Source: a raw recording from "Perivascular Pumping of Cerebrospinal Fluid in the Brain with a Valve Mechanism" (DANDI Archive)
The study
The authors image penetrating branches of the middle cerebral artery in living mice by two-photon microscopy, at two depths (0 and 100 µm), and puff air on the whiskers to study the blood-flow response to neural activity. They ask how arterial wall motion could pump cerebrospinal fluid along the spaces around these vessels.

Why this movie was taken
It is one of many similar recordings from several mice, not chosen for what it shows, and may be uneventful. It is recording 2 of mouse 312, a female C57BL/6JRj, 80 days old. Depth is 100 µm according to the session name; the file's stock description says 0 µm. FITC dye in the blood (910 nm excitation) makes vessel lumens bright, so their width reports diameter; the vessel wall and surrounding fluid are not labelled. The single grayscale panel shows the artery in cross-section, the round profile near the centre, with other vessels around it. Baseline 0 to 30 s, air puffs 30 to 60 s (protocol timing), no stimulus 60 to 89 s. The 178 frames each average 57 raw frames (0.5 s), so heartbeat pulsation is not resolved. Contrast is fixed; motion and bleaching are uncorrected; comb-like edges are a scan artefact. Scale is not recorded, and the picture may be rotated or mirrored.

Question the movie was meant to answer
Does the artery's lumen diameter or position change during or after whisker stimulation, and if so, when and by how much?

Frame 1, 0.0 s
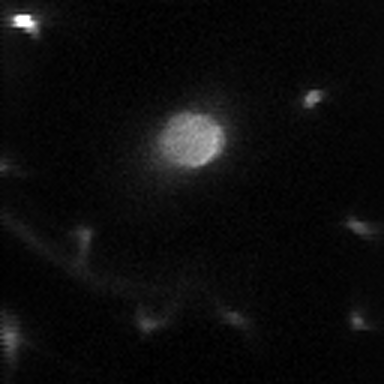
A penetrating artery, a branch of the middle cerebral artery, carries blood down into the cortex here and feeds the capillaries around it. Its FITC-filled plasma fills a single broad, nearly round lumen, slightly wider in one direction, as expected of a vessel cut almost across its axis. The much smaller bright spots and the faint oblique thread are neighbouring vessels, probably mostly capillaries and a branch lying partly out of the focal plane. This sparse microvascular surround fits a plane within the cortex, as the session name says, rather than the pial surface.

Around the lumen, in the dark unlabelled rim, should lie endothelium, a ring of smooth muscle, and a fluid-filled perivascular space bounded by astrocyte endfeet. Smooth muscle tone sets the lumen's width. In other work, whisker input excites barrel cortex neurons, whose signals, with astrocytes and endothelium, relax that muscle within a second or two; the widening artery brings in more blood and would squeeze the surrounding fluid.

The artery is now at rest, 30 s before the puffs. The lumen is open and evenly filled, with a well-defined edge, so it gives a usable reference width. One frame cannot show whether its tone is steady; spontaneous vasomotion could shift it before any stimulus.

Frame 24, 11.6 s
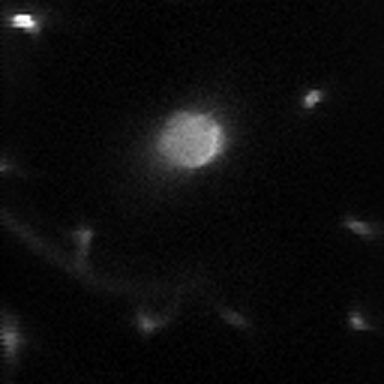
The artery holds a nearly steady resting tone through the first third of the baseline. Its lumen keeps its rounded outline and stays within about 2% of one width from 0 to 11.6 s, though it is smoothly 1 to 2% wider from about 8 s. Smooth muscle contraction is therefore probably balancing blood pressure, and any slow vasomotion so far is very small; a slight change of focus could produce a difference of that size too. The lumen and neighbouring vessels have moved by well under 1% of the arterial diameter, so neither the tissue nor the artery is drifting appreciably.

A brighter crescent persists along one side of the lumen. Red cells exclude the dye, so it may mark a plasma-rich layer beside the wall where fewer cells pass, averaged over many of them; a tilted vessel or uneven optics could also produce it. It does not by itself indicate dilation.

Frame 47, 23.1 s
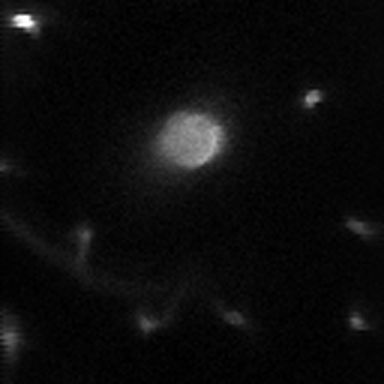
The artery keeps its resting tone to 23.1 s, still before the puffs are due. Its lumen gives back a little over 1% around 15 s and then stays within about 1% of the same width, so it wanders slowly instead of building in one direction. Any spontaneous vasomotion over this stretch is therefore only 1 to 2% in size and not clearly rhythmic. Artery and capillaries hold nearly the same positions relative to each other, so the tissue is stable enough for a later change in width to be meaningful.

The brighter crescent stays on the same side of the lumen, and a faint haze extends from the opposite side. That lasting asymmetry would fit an artery running slightly obliquely through the focal plane, with out-of-focus lumen adding the haze. A plasma-rich layer thicker on one side remains possible, since red cells are not resolved here.

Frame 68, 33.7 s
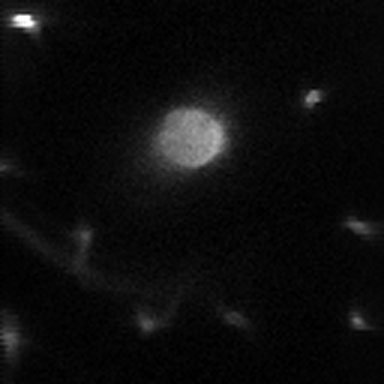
The artery begins to dilate a few seconds into the puff period. Its lumen holds its resting width through the end of baseline and for about the first 2 s of scheduled stimulation, then widens visibly between 32.2 and 33.7 s. By eye it is now roughly 5 to 10% wider than at 23.1 s, beyond the earlier variation between frames. The timing fits functional hyperaemia: active barrel cortex probably triggers vasodilator signals that lower smooth muscle calcium, so the muscle relaxes and blood pressure pushes the wall outward.

The widening is uneven. The wall facing away from the faint oblique branch moves out most, while the opposite wall hardly moves, perhaps because it is more tightly held. Neighbouring capillaries stay in place, which argues against sideways drift, though a small focal shift along a tilted artery could contribute. The bright crescent has become broader and less sharp. If the outer boundary yields little, the moving wall would squeeze the unlabelled perivascular fluid.

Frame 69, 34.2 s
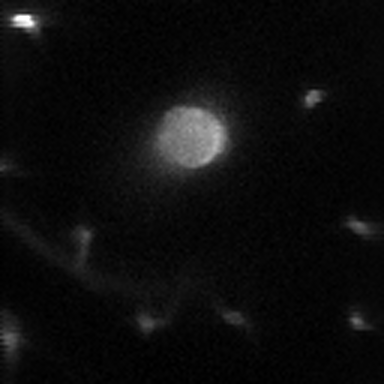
The artery keeps dilating, so the change seen at 33.7 s was not a one-frame fluctuation. Its lumen gains roughly another 3% in width over this half second, several times the usual difference between neighbouring frames, and averaged over directions it is now about 11% wider than at rest. Smooth muscle is probably still relaxing, with blood pressure pushing out the loosened wall.

The wall away from the oblique branch again moves most, while the opposite wall stays nearly fixed. The lumen's centre therefore shifts slightly, although the nearby capillaries hold their places. This favours uneven wall motion over whole-tissue drift, but a focal shift along a tilted artery is not excluded.

The crescent is sharper again, so its blurring at 33.7 s was brief, perhaps from motion during averaging. A dimmer margin now lies outside it, possibly lumen newly occupied as the wall moved outward.

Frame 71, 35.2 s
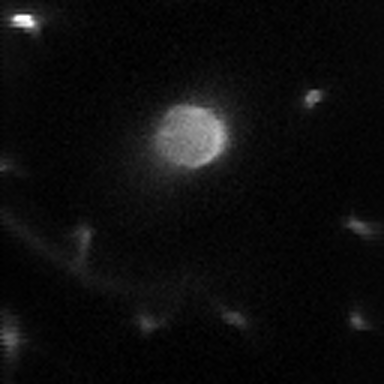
The artery is still dilating, but more slowly than at onset. Its lumen gains about another 2 to 3% in width, nearly all by 34.7 s, and then holds that size to 35.2 s. The gain is well beyond the usual difference between neighbouring frames, so smooth muscle relaxation is probably continuing. Averaged over directions, total widening is now about 13% above rest. The slowing may mean the wall is nearing a new balance between residual muscle tone, wall stiffness and blood pressure, but one second is too short to call it a plateau.

The expansion remains uneven: the wall away from the oblique branch moves farthest, the crescent side and the flank opposite it move about half as far, and the wall nearest the branch stays almost fixed. Capillaries hold their positions to within about 1% of the arterial diameter, again arguing against tissue drift.

The crescent now blends into the edge, so the dimmer margin outside it at 34.2 s was not a lasting layer and is weak evidence for newly occupied lumen.

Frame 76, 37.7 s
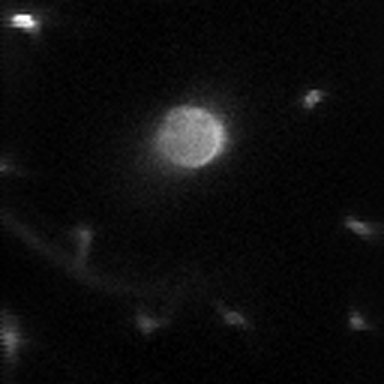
The artery passes its first peak and gives back a little of its dilation between 35.2 and 37.7 s, with the puffs still scheduled to continue. Its lumen narrows smoothly from about 13% to about 10% above resting width, losing a little in nearly every frame, so the change is small but not noise. Peak width therefore came roughly 5 s after scheduled puff onset. Smooth muscle is probably regaining some tone after the initial burst of vasodilator signals, although most of the relaxation remains. In awake mice given 30 s of whisker puffs, penetrating arterioles also peaked within the first 5 s (PMC9780254).

The small loss is mainly at the wall facing away from the oblique branch and at the flank opposite the crescent, the two places that had moved out strongly, while the wall nearest the branch stays put and the capillaries hold their places. The retreating wall would let a little perivascular fluid back into its space; faster heartbeat pulsation is averaged out.

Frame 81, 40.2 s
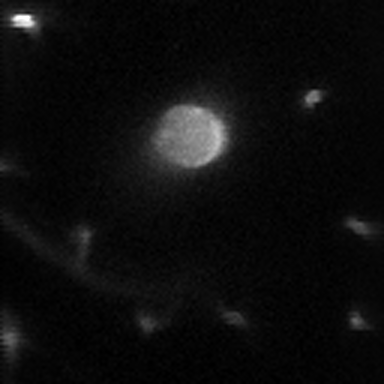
The artery begins to dilate a second time, about 9 to 10 s into the scheduled puffs. Its lumen slips to just under 10% above rest around 38 s, turns, and then widens over several successive frames to about 13% at 40.2 s, already back at the first peak. The slight narrowing after that peak was thus a dip between two dilations and not a return to rest. Smooth muscle has probably relaxed again, which could reflect a second rise in neuronal activity, slower vasodilator signals from astrocytes or endothelium, a change in the animal's arousal, or an oscillation in arterial tone; nothing here reports which.

The gain again involves the wall facing away from the oblique branch and the hazy flank opposite the crescent, with little movement of the wall nearest the branch. Because the same wall moves as in the first dilation, and the capillaries stay in place, a renewed local dilation is more likely than a focal change, although the hazy edge alone would be hard to trust.

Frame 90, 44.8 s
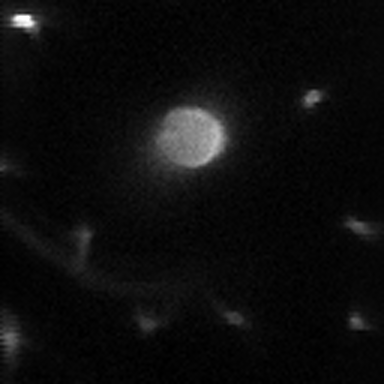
The artery completes a second dilation and then begins to give it back while the puffs are still scheduled to continue. Its lumen reaches its greatest width at about 41.2 s, roughly 15% above rest and slightly beyond the first peak, then narrows steadily to about 9% at 44.8 s. The wall facing away from the oblique branch moves out and then back furthest, the hazy flank also retreats, and the wall nearest the branch stays almost fixed. The wall that expanded most is thus also the one returning.

Smooth muscle is probably regaining tone as neurons adapt to the repeated puffs or vasodilator signals wane. In other work on awake mice, dilation kept growing through 30 s of puffs (PMC9780254), so a fall this early is not the only possible course. Perivascular fluid could re-enter the space vacated by the wall.

The oblique branch is now visible along more of its length and a capillary near it has changed outline, so a slight focal shift may contribute, but the steady frame-by-frame narrowing fits a real loss of dilation better.

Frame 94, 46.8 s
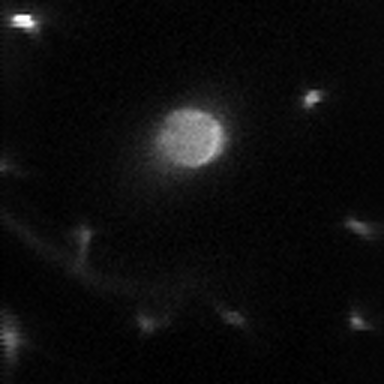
The artery keeps narrowing from 44.8 to 46.8 s, with the puffs still scheduled to continue. Its lumen loses about another 3%, ending roughly 6% wider than at rest, in a sequence of small steps in the same direction. The decline is only slightly slower than before, so no lower plateau has yet been reached. Smooth muscle has probably regained more than half of the tone it had lost, with a weakening vasodilator drive opposing it.

The loss is again mainly at the wall facing away from the oblique branch, while the wall nearest the branch stays fixed. The oblique branch has faded again without the lumen rewidening, which weakens focal shift as the full explanation for the narrowing, though it does not exclude it.

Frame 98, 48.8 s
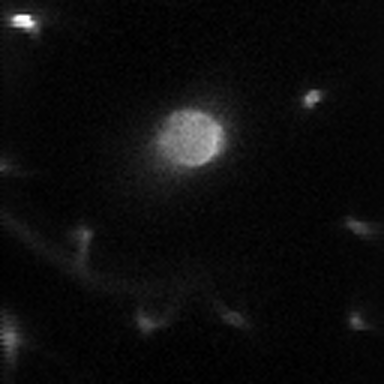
The artery continues its slow return toward rest, about 19 s into the scheduled puffs. Its lumen narrows by another 2%, from roughly 6% to 4% above resting width at 48.8 s, and each second now brings a smaller loss than the last. This tapering course fits smooth muscle tone recovering gradually toward its resting level as the vasodilator drive fades, and not an abrupt constriction. Whether it ends at rest or at a small remaining dilation cannot yet be told.

The loss is again mostly at the wall facing away from the oblique branch. The flank opposite the crescent looks slightly flattened at the end. The capillary beside the oblique branch again shows more of its curved course, which suggests a small focal shift that could account for the flattened flank, but not for a decline that has run smoothly since about 41 s.

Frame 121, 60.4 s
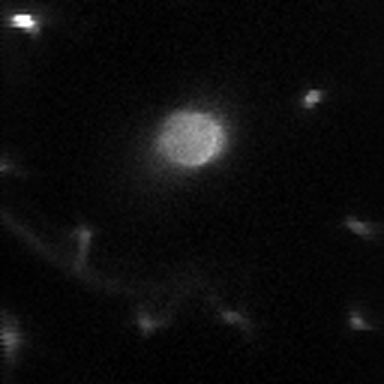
The artery settles at a small remaining dilation by the end of the scheduled puffs. Its lumen keeps narrowing until about 52 s, when it is 2 to 2.5% wider than at rest, then widens slightly to about 4.5% around 58 to 59 s and is about 3.5% above rest at 60.4 s. The low point lies near the spontaneous wander seen in the baseline; the later small rise goes a little beyond it. The wall facing away from the oblique branch still sits slightly outward and the crescent side moves out a little in the small late rise, while the wall nearest the branch stays fixed.

Smooth muscle has therefore regained most of its tone during stimulation, before the puffs were due to stop. Neuronal adaptation, which is known for repeated whisker stimulation (PMC8113387), or waning vasodilator signals could explain this. The flattened flank at 48.8 s does not persist, which fits a transient focal shift. At 60.4 s it is too early to see any response to the puffs ending.

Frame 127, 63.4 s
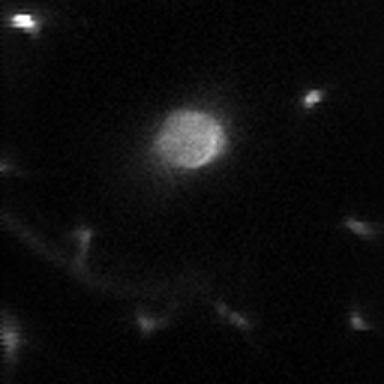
The artery starts to widen again about 2 s after the puffs are due to stop. Its lumen dips to about 3% above rest at 61.4 s, then grows in every following half second to nearly 6% at 63.4 s. That is only some 2% wider than at 60.4 s, but the steady rise is larger than the difference between neighbouring frames. Smooth muscle may be relaxing in response to the puffs ending, which is itself a change in sensory input, or through spontaneous vasomotion; one rise cannot separate these.

The pattern differs from the stimulus dilation, because the wall nearest the oblique branch now moves outward too, along with the hazy flank, while the wall facing away gains little. The capillary at the end of the branch has lengthened into separate bright spots and the crescent is sharper, with a dim margin outside it, so a small focal shift may contribute. A shift along a tilted artery should, however, slide the whole outline, and here the opposite walls do not retreat. Some renewed dilation is therefore plausible.

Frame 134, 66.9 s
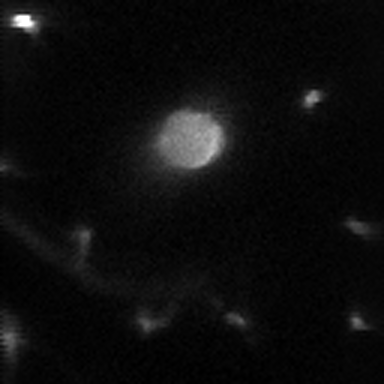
The artery widens a little further and then begins to narrow. Its lumen reaches about 7% above rest near 64.5 to 65 s, roughly 5 s after the puffs were due to stop, and eases back to between 5 and 6% at 66.9 s. This is about half the size of the stimulus dilations, and it builds and fades smoothly over several seconds, as a brief relaxation of smooth muscle would. A response to the end of the puffs is a reasonable guess; spontaneous vasomotion could look the same.

Unlike the stimulus dilations, this one is spread around most of the outline: the wall nearest the oblique branch and the hazy flank are both outward, and the edge near the branch stays sharp, which argues against simple blurring. The capillary near the end of the branch has shortened to a single bright spot, and the crescent is broader and less sharp. These changes partly reverse those at 63.4 s while the artery stays wider, so a focal shift alone does not explain the widening well, although some contribution is possible. The capillary's bright spot may instead be plasma between slow or held-up red cells.

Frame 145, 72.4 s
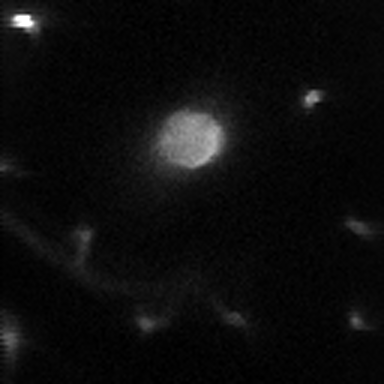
The artery narrows slowly from 66.9 to 72.4 s, from between 5 and 6% to about 3.5% above resting width, some 12 s after the puffs were due to stop. The loss is small in any one second but goes in one direction, so smooth muscle tone is probably recovering gradually from the late widening. There is no constriction below rest. The walls draw in by small amounts on several sides, including the one nearest the oblique branch, and such slow motion should displace little perivascular fluid.

At 72.4 s the lumen looks slightly more angular, with a flattened lower hazy flank. The capillaries by the oblique branch dim or lengthen at about the same time while keeping their places, so a small focal shift or brief motion during averaging is more likely than local constriction.

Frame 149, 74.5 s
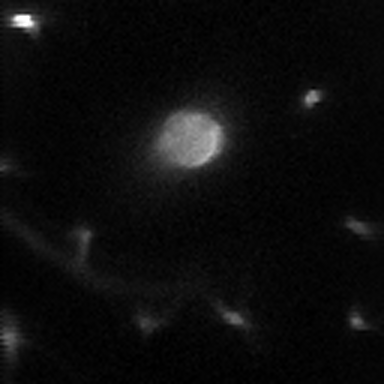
The artery is still easing back toward rest from 72.4 to 74.5 s, about 14 s after the puffs were due to stop. Its lumen narrows by about 1% at most and is now 2 to 3% above its resting width, so smooth muscle tone is close to its resting level. The wall facing away from the oblique branch stays almost in place. The angular outline seen at 72.4 s has become rounder again, which supports the earlier reading that it was not local constriction.

The two capillaries beyond the oblique branch change in opposite ways while keeping their places: one has dimmed, and the other is much brighter and longer at 74.5 s only. The arterial crescent is also sharper, with a dim margin outside it. A small focal shift could contribute to all of this, but the other vessels in view hardly change with it. A brief gap in the dye-excluding red cells passing through could brighten that one capillary, though it would not account for the crescent.

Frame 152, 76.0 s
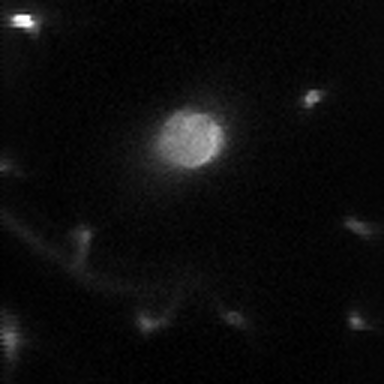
The artery holds its width from 74.5 to 76.0 s, still 2 to 3% above rest about 16 s after the puffs were due to stop, so smooth muscle tone is close to its resting level and no constriction follows. The wall facing away from the oblique branch looks slightly uneven at 76.0 s, with a faint bump, but this is a single-frame change and may be motion during averaging.

The two capillaries beyond the branch swap again: the one that had brightened dims over about 1 s, while its neighbour brightens and shows more of its curved course. Because the arterial crescent also loses sharpness, a small focal shift is possible, but the more distant vessels do not change with them, so independent passage of red cells and plasma through each capillary is at least as likely.

The dimmed capillary ends as a small ring with a darker centre. Dye-excluding red cells along its axis, surrounded by a plasma sleeve, could produce this if the vessel is now cut nearly end-on; one frame cannot show whether its flow has changed.

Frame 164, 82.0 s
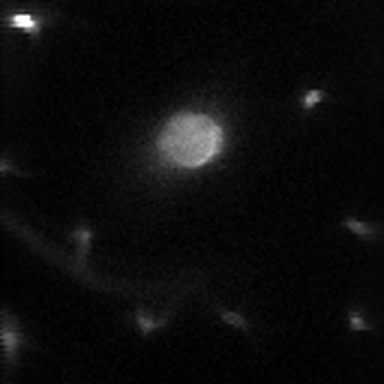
The artery completes its slow return to rest between 76.0 and 82.0 s, about 22 s after the puffs were due to stop. Its lumen narrows smoothly from about 3% above resting width to that width by about 82 s, so smooth muscle has probably regained its resting tone, with no constriction below it. The wall facing away from the oblique branch ends slightly further in and smooth again. The faint bump at 76.0 s therefore did not last, which fits motion during averaging better than a local change in tone. With the wall moving this slowly, diameter change should be displacing little perivascular fluid, although heartbeat pulsation is not resolved here.

The capillary that looked like a small ring loses its dark centre, regains it around 78 to 79 s, and ends as a short, filled, oblique profile, without moving from its place. Small focal shifts that cut it at different angles, or red cells passing through it, could explain these changes; they do not by themselves show altered flow.

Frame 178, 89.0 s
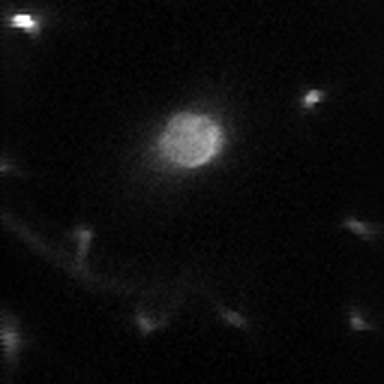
The artery ends at its resting width. Its lumen loses about 1 to 1.5% by 84 s and then holds to 89.0 s, level with its width in the seconds just before the first dilation, so smooth muscle tone shows no convincing undershoot up to 29 s after the puffs were due to stop. The capillaries hold their places. The crescent sharpens around 85.5 s, with a dim margin outside it, then broadens again without a lasting change in width, as a small focal shift would produce.

Over the whole recording, the main response is a dilation starting about 2.5 to 3 s into the scheduled puffs, with two peaks of roughly 13% and 15% at about 35 and 41 s, largely faded by 50 s. A smaller widening of about 7% followed near 65 s and faded over 15 s or more. The wall moved unevenly in the main response, but the artery made no lasting change of position beyond slight drift. This probably reflects functional hyperaemia with a waning drive, and would have squeezed perivascular fluid slowly and repeatedly. That fluid is unlabelled, and a single trial cannot rule out spontaneous vasomotion or some contribution from focus.

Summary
A penetrating artery brings blood into the cortex, and smooth muscle tone sets its width. From 0 to about 32 s the lumen kept a nearly steady, slightly oval resting shape, wandering by only 1 to 2%. Between 32.7 and 33.2 s, about 2.5 to 3 s into the scheduled puffs, it began to widen, and it was about 13% wider at 35.2 s. It slipped to about 10% near 38 s, widened again to a second peak of about 15% at 41.2 s, then narrowed to 9% at 44.8 s, 4% at 48.8 s and 2 to 2.5% near 52 s, while the puffs were still due. A smaller widening, to about 7%, followed at 64.5 to 65 s and faded slowly, reaching resting width by about 82 s.

The main response probably reflects functional hyperaemia: active neurons drive smooth muscle to relax, and tone returns as the drive wanes. The widening would have squeezed perivascular fluid, but that fluid is unlabelled.

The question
Yes, the lumen widened during the stimulus. Averaged over directions, diameter grew by about 13% and then 15% (35.2 and 41.2 s, against the first 30 s), by more across the short axis than along the long one. The gain was down to 6% by 46.8 s and 3 to 4% at 60.4 s, when the puffs had just been due to end. After the puffs there was a smaller, slower widening (about 7% near 65 s) and no convincing undershoot (89.0 s). The lumen's centre shifted temporarily by about 6 to 7% of the diameter toward the wall that moved most, while the surrounding vessels shifted by about 1% at most, so the artery as a whole was not clearly displaced.

The movie answers most of the question for this trial. The stimulus dilation and its timing are clear, and in another recording of the same artery it began at the same time with the same one-sided wall motion. The widening after the puffs is less certain, because a capillary nearby changed at about the same time and focus may have contributed. One trial cannot prove that the puffs caused either change.

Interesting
1. The stimulus dilation was one-sided and made the oval lumen rounder. The wall facing away from the oblique branch moved most, and the wall nearest it hardly moved. The artery may be held against tissue on one side, with more perivascular space on the other; spaces around penetrating arteries are often off-centre (PMC6585017). Sure of the motion, unsure of the cause. Test: label the wall, endfeet and perivascular fluid, and image in three dimensions.

2. The dilation had two peaks 6 s apart, and tone then largely returned during continued stimulation. In awake mice given 30 s of puffs, others saw an early peak followed by growing dilation that partly depends on astrocyte calcium (PMC9780254); here the response faded instead. Neuronal adaptation, waning vasodilator signals or changes in arousal could explain it. Sure of the time course, unsure of the mechanism. Test: repeat trials while recording neuronal, astrocyte and smooth muscle calcium, and the animal's movement.

3. The artery widened again after the puffs were due to end, on most sides. It could be a response to the change in sensory input, since the same artery dilated by about 15% shortly after the puffs were due to end in another recording, but there it was faster and one-sided. Spontaneous vasomotion or a focal shift remain possible. Moderately sure of the widening, unsure of the cause. Test: average many trials with different puff durations and track focus with a z-stack.

4. A bright crescent persisted on one side of the lumen. It could be a lopsided plasma-rich layer, perhaps from red cells distributed unevenly downstream of a bend or branch. Low confidence, since vessel tilt could produce it. Test: label red cells, use fast line scans, and take a z-stack to measure tilt.

